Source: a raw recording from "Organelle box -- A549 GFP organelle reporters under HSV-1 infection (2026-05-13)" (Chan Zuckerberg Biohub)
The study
Live A549 human lung adenocarcinoma cells, each well carrying one GFP-tagged organelle marker, were left uninfected or given mCherry-tagged herpes simplex virus 1 (HSV-1) at MOI 3 and imaged on a spinning-disk confocal. The marker here is EEA1, for early endosomes.

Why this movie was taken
It is one of 16 fields of the infected EEA1 well; 9 fields of an uninfected well (D4) are the control. Nobody chose it for what it shows. Top left: GFP-EEA1, a maximum projection that may not span the cells' whole depth. Top right: label-free phase, one plane. Bottom left: the virus's mCherry, which fills infected cells, one plane. Bottom right: Hoechst (DNA), one plane. There are 8 frames, at 0, 3, 6, 9, 12, 15, 18 and 21 h after virus was added; 0.352 µm per pixel. Cells can move, divide or detach unseen between frames. Fluorescence is shown at fixed contrast with gamma 0.7, and the brightest parts can saturate; bleaching, drift and focus are uncorrected. Fields of one well may overlap and are not independent replicates.

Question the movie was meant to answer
What, if anything, happens to the EEA1 signal, cell shape, viral mCherry and nuclear DNA over 21 h after virus is added, and how does this compare with uninfected cells?

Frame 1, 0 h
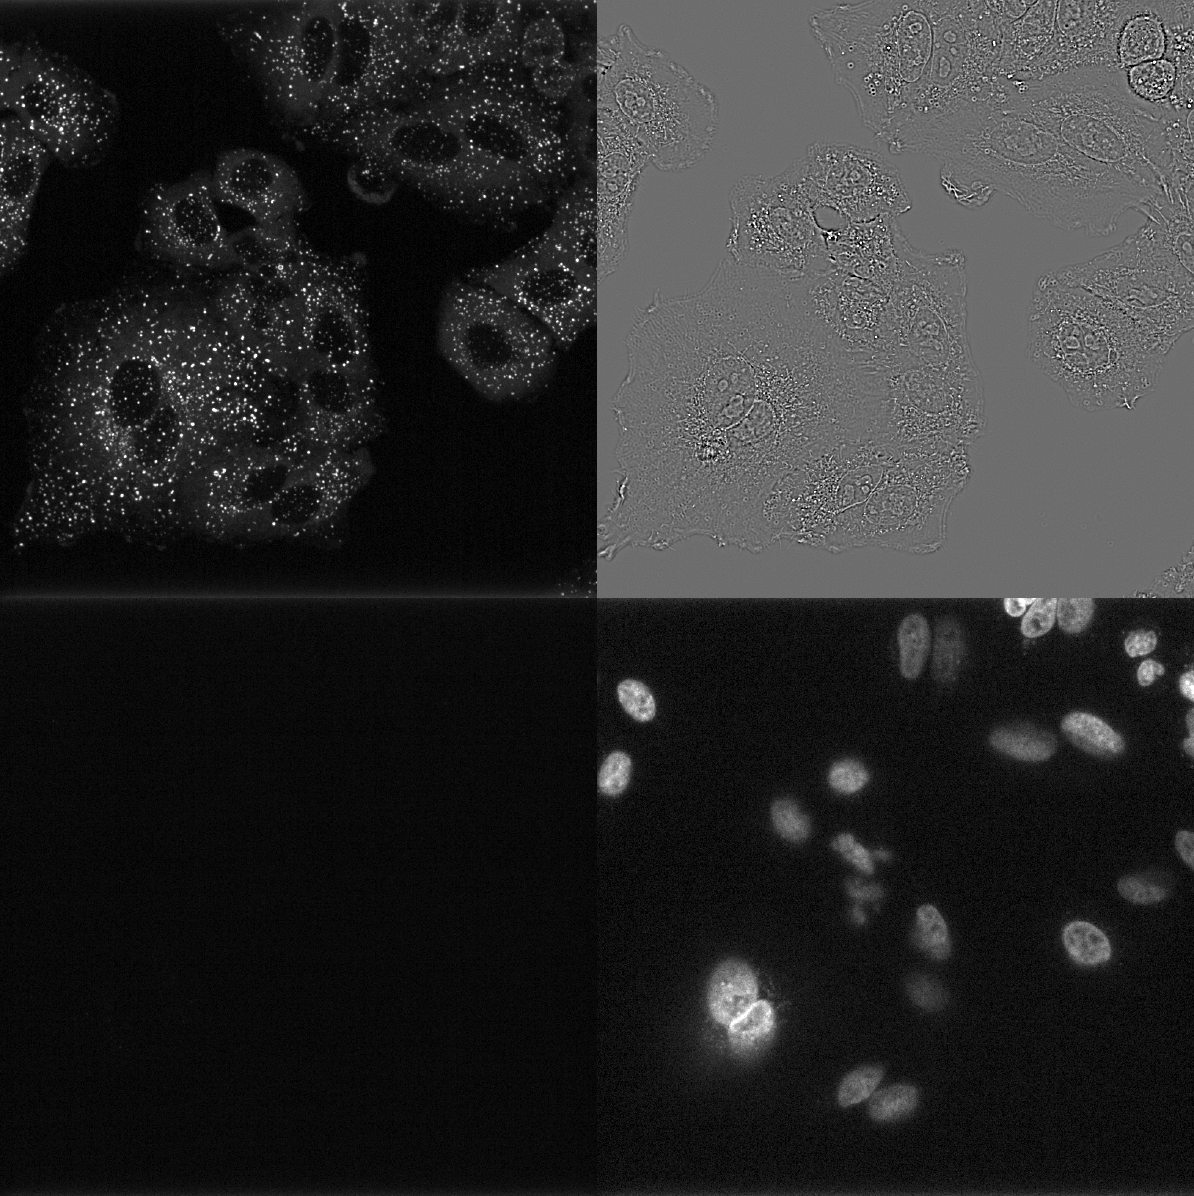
These A549 lung epithelial cells carry GFP on EEA1, a Rab5 effector that binds PI3P on early endosomes and tethers incoming vesicles for fusion, so each punctum reports a sorting endosome or a cluster of them, while the haze reports EEA1 free in the cytosol. HSV-1 fuses at the plasma membrane or from endocytic vesicles, depending on the cell type. Its capsids then ride microtubules to nuclear pores and release DNA for transcription and replication in the nucleus. The experiment asks whether this programme alters endosomes, cell shape and chromatin.

At 0 h the cells look uninfected: viral mCherry is at background, as expected before viral genes are expressed, though this cannot show whether virions have already bound. Discrete EEA1 endosomes are scattered through the cytoplasm, and cytosolic signal is low over the nuclei; dots there probably lie above or below them in the projection. The cells are spread and adherent, in islands with thin ruffled margins. Most nuclei are oval with textured chromatin and visible nucleoli.

The population is already uneven. One very large cell seems to hold two abutting nuclei, a few nuclei in the central island are lobed or fragmented, and two neighbouring rounded cells with small, lobed nuclei may have just divided. These predate any visible infection, so they should not be credited to the virus later.

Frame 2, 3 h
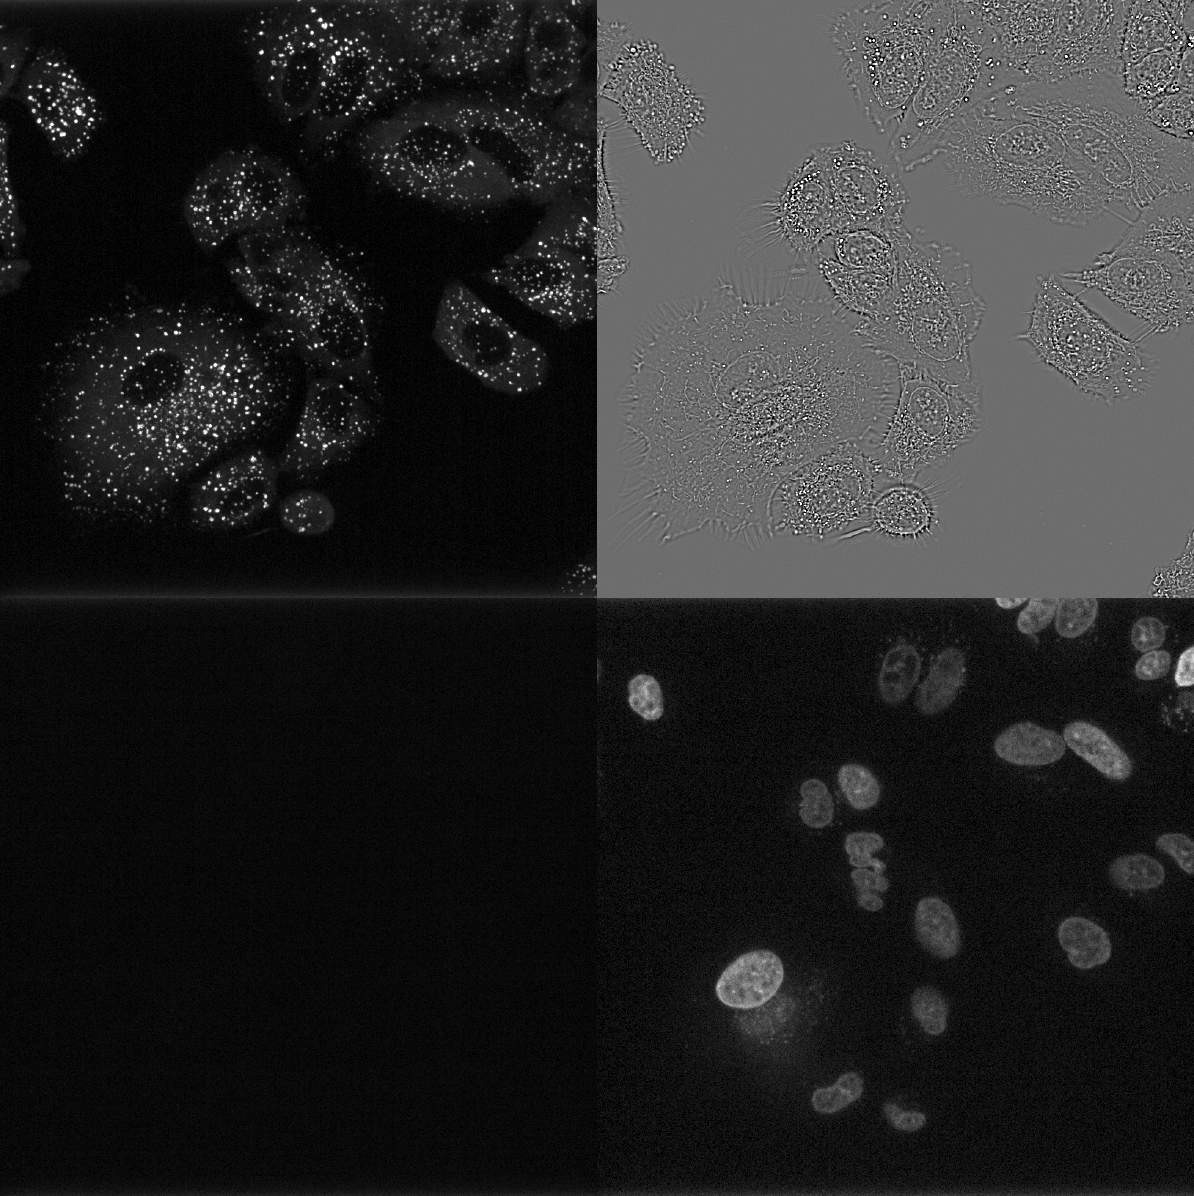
The cells are pulling in their margins and loosening contact with neighbours before any viral mCherry is detectable. Thin retraction fibres, left where adhesions held as the edge withdrew, now fringe the giant cell and others, and gaps open in the central island. One cell at the island's lower edge has rounded up; its small, bent nucleus lacks condensed chromosomes, which argues against mitosis. Actomyosin contraction or adhesion loss probably drives this. Uninfected cells hold or extend their spread area over the same 3 h, so imaging stress is an unlikely cause. Early HSV-1 signalling or gene expression is the likelier one, since reporter signal lags behind entry, though another component of the inoculum cannot be excluded.

EEA1 endosomes remain discrete but become fewer and brighter in several retracted cells, most clearly at upper left, whereas uninfected endosomes keep their number and grow slightly dimmer. Endosome fusion could do this, as could crowding of puncta in projection as cells contract.

The rounded pair has flattened and its nuclei have become smoother, supporting recent division. Nuclei dim in Hoechst in uninfected cells too, so dye or focus, not infection, probably explains it.

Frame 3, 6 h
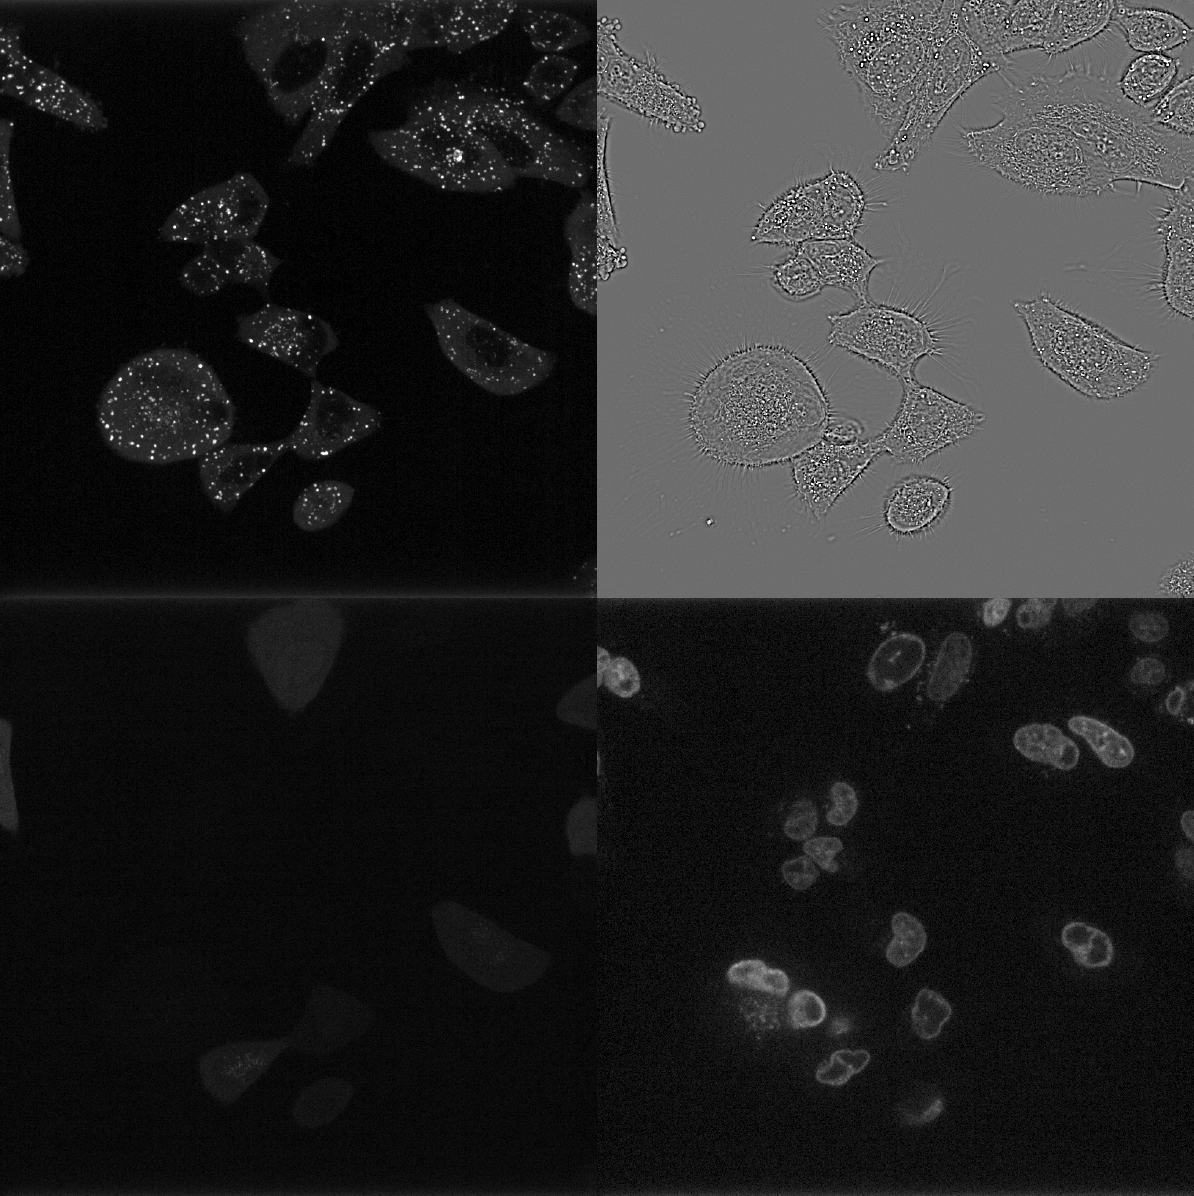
HSV-1 gene expression is now detectable, and nuclei are being reorganised. Viral mCherry fills several cells dimly, including the upper cell, the elongated cell at right and the lower-island cells. In the island cell beside the giant cell it is already brighter over the nucleus than in the cytoplasm and finely speckled there, so some tagged protein is nuclear from the start. In the clearest positive cells, Hoechst-stained chromatin forms a rim or partition around dark cavities, probably replication compartments pushing host DNA aside. The upper nucleus already had dark patches at 3 h, so the process may have begun then. One of the upper-right pair has a round cavity without visible mCherry, so the reporter probably lags behind nuclear changes. The giant cell's two nuclei are folded, and dark areas there are harder to interpret.

Retraction has accelerated: the giant cell has rounded to less than half its spread area, and the island hangs together by narrow bridges, while uninfected cells keep spreading. This fits infection.

EEA1 puncta per area fall in the giant and elongated cells and stay sparse in the upper cell, which had few at the outset, while haze remains. Uninfected cells keep theirs, so bleaching alone is unlikely; EEA1 may leave endosomes, perhaps through reduced PI3P or Rab5. One mCherry-negative cell instead gathers endosomes into a cluster near its nucleus.

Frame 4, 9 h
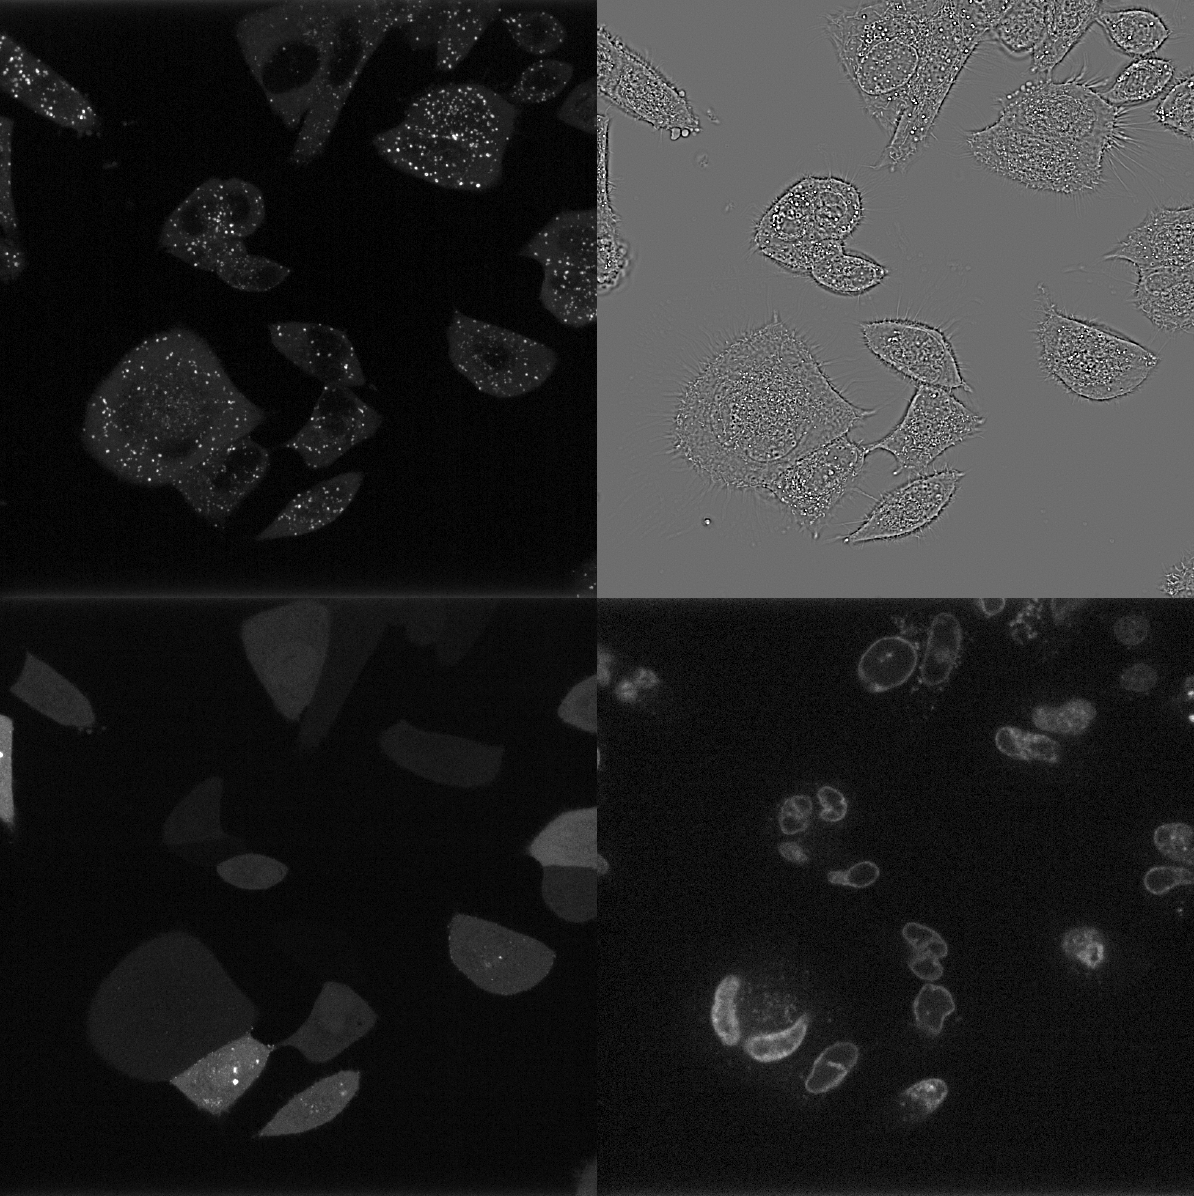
HSV-1 expression is now rising across most of the field, and replication is probably remodelling nuclei on each cell's own schedule. Viral mCherry has brightened in cells already positive, most steeply in the island cell beside the giant cell, where two compact, very bright foci now overlap the nucleus. It has appeared in the giant cell, one of the upper-right pair and central-island cells, but the recently divided pair remains negative. In other HSV-1 work, gene-expression onset can differ by more than 3 h between cells [PMC5671993]. Chromatin is reduced to thin rims and internal strands in many nuclei, most completely in the upper cell. The upper right-hand island cell gains nuclear cavities while its mCherry is barely detectable, supporting reporter lag.

EEA1 endosomes are nearly gone from the upper cell, leaving cytosolic haze, yet mCherry-positive cells at the right edge keep many puncta. Loss may depend on infection stage, but reporter brightness alone does not predict it. The perinuclear cluster has dispersed.

Retraction is not one-way: the giant cell has partly respread and the rounded cell is now spindle-shaped, while the upper-right pair contracts. The giant cell's two nuclei are now chromatin-filled crescents around a granular zone.

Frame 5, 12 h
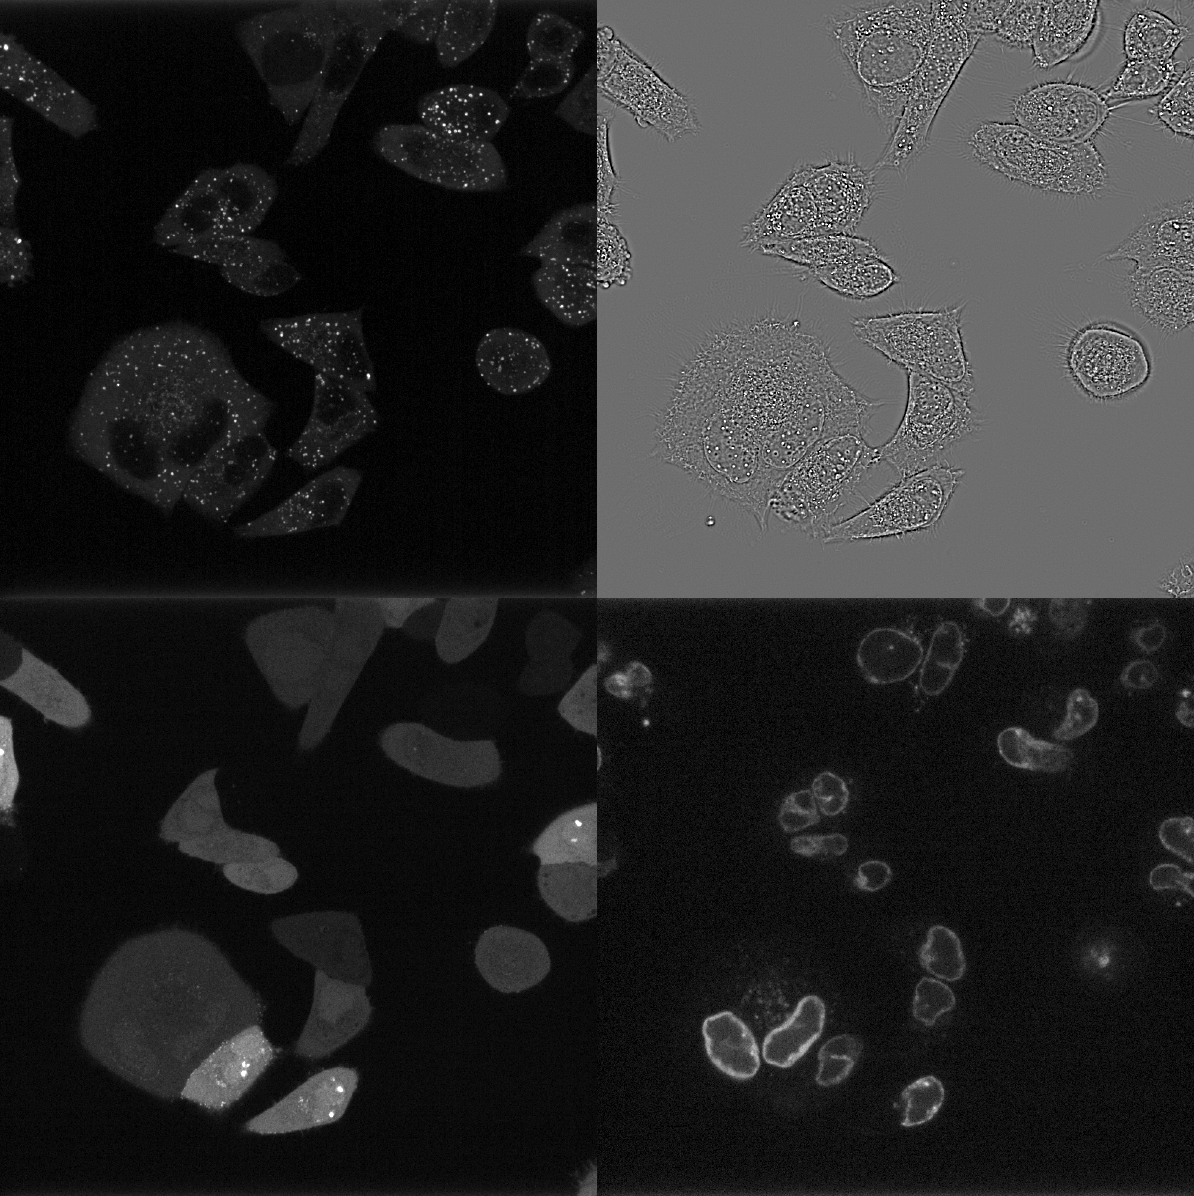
HSV-1 has probably taken over the giant cell's two nuclei: in 3 h the chromatin-filled crescents have swollen and emptied into bright rims, as expected if replication compartments push host DNA outward. Its viral mCherry roughly doubles from a low level. The upper cell's mCherry stays flat although its nucleus was emptied earliest, so reporter level is a poor clock for nuclear stage. Elsewhere expression climbs, notably in the central island and the lowermost cell. The recently divided pair now turns on mCherry faintly, with chromatin already rimmed, so it lags the first cells by about 6 h. The brightest cells carry mCherry foci overlapping their nuclei, now also in the lowermost cell, perhaps viral protein assemblies or aggregates.

The upper-right pair offers a useful contrast: the mCherry-positive cell has dimmer EEA1 endosomes than its nearly negative neighbour, though the neighbour's compaction could also concentrate puncta. The giant cell keeps roughly the number of small endosomes it had at 6 h, after its earlier fall, so nuclear emptying does not itself require further loss.

The isolated right cell rounds up without losing its EEA1 puncta; its blurred nucleus has probably left the focal plane. The giant cell stays spread and the right-hand island cells broaden, so rounding is not synchronous.

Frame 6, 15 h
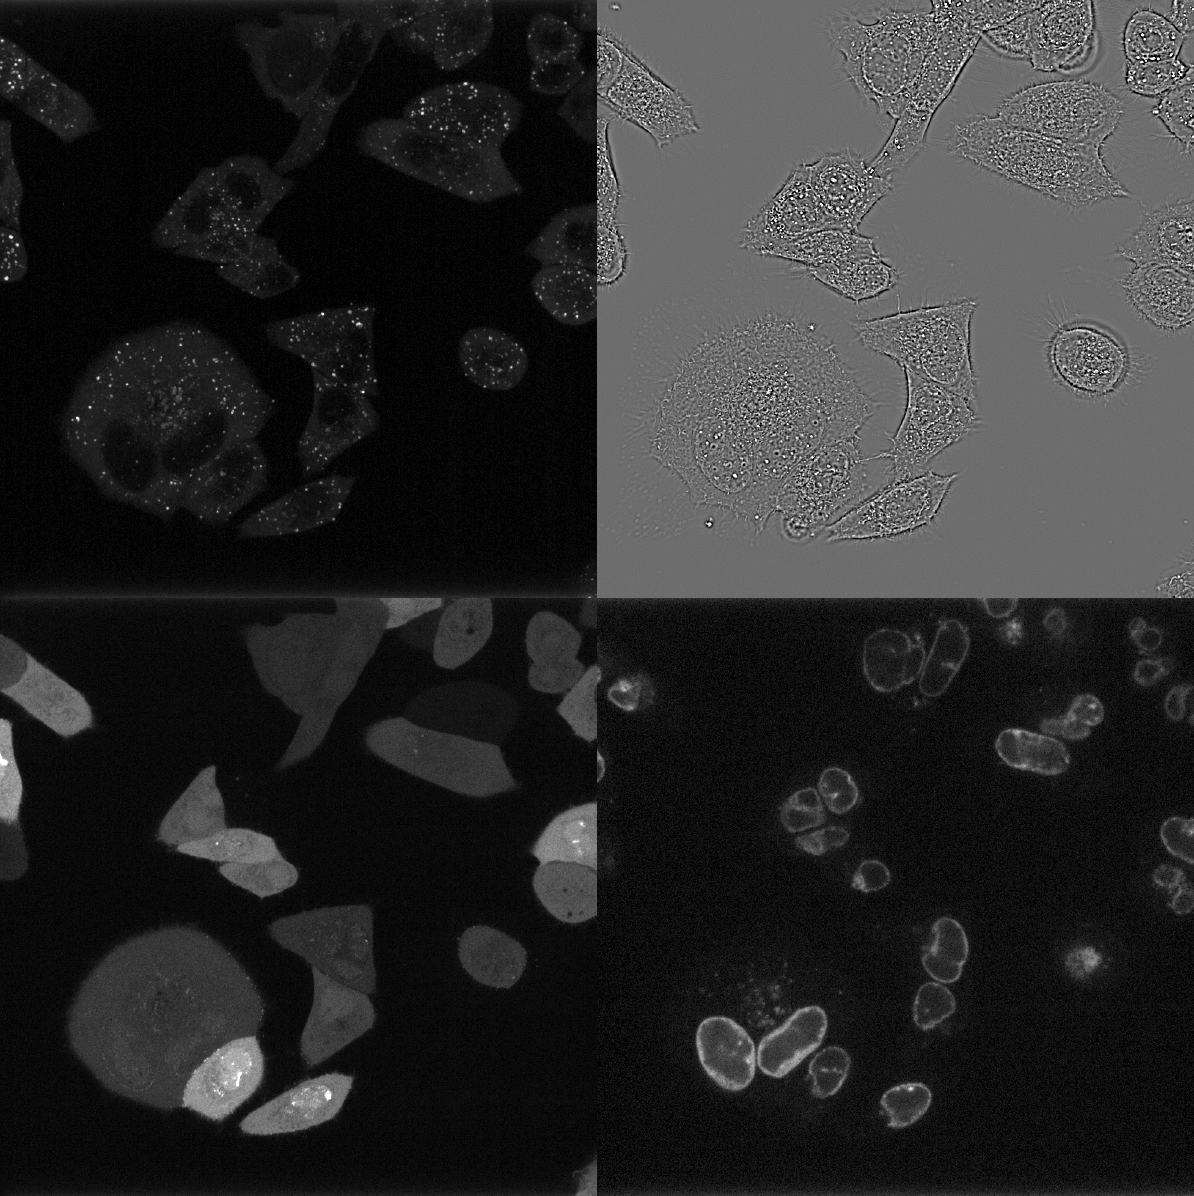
HSV-1 infection is entering a phase of nuclear protein build-up. In the lowermost cell, viral mCherry becomes more concentrated over the nucleus; in the bright cell beside the giant cell, nucleus and cytoplasm brighten together, keeping the nuclear enrichment it already had. Nuclear foci in both become more numerous or elongated. Finer foci also appear over nuclei in the central island and in a dim right-hand island cell, so they are not confined to the highest expressers. They may be sites of capsid protein accumulation or assembly, but the tagged protein is unknown. In other work, some tagged versions of the capsid protein VP26 formed nuclear aggregates that often lacked capsids [PMC3432071].

The giant cell's nuclei swell and smooth from kinked to oval while Hoechst-stained chromatin stays at their rims, consistent with continued expansion of replication compartments. Its peripheral EEA1 endosomes persist, and granular EEA1 signal brightens in the zone between the nuclei.

The upper-right pair has respread, yet the cell without earlier mCherry, now faintly positive, keeps brighter endosomes than its more strongly positive partner. Compaction therefore explains the contrast less well, and infection-linked EEA1 loss remains plausible. EEA1 puncta also dim in the lowermost cell and drop sharply in the bright cell. The isolated cell stays rounded without detaching.

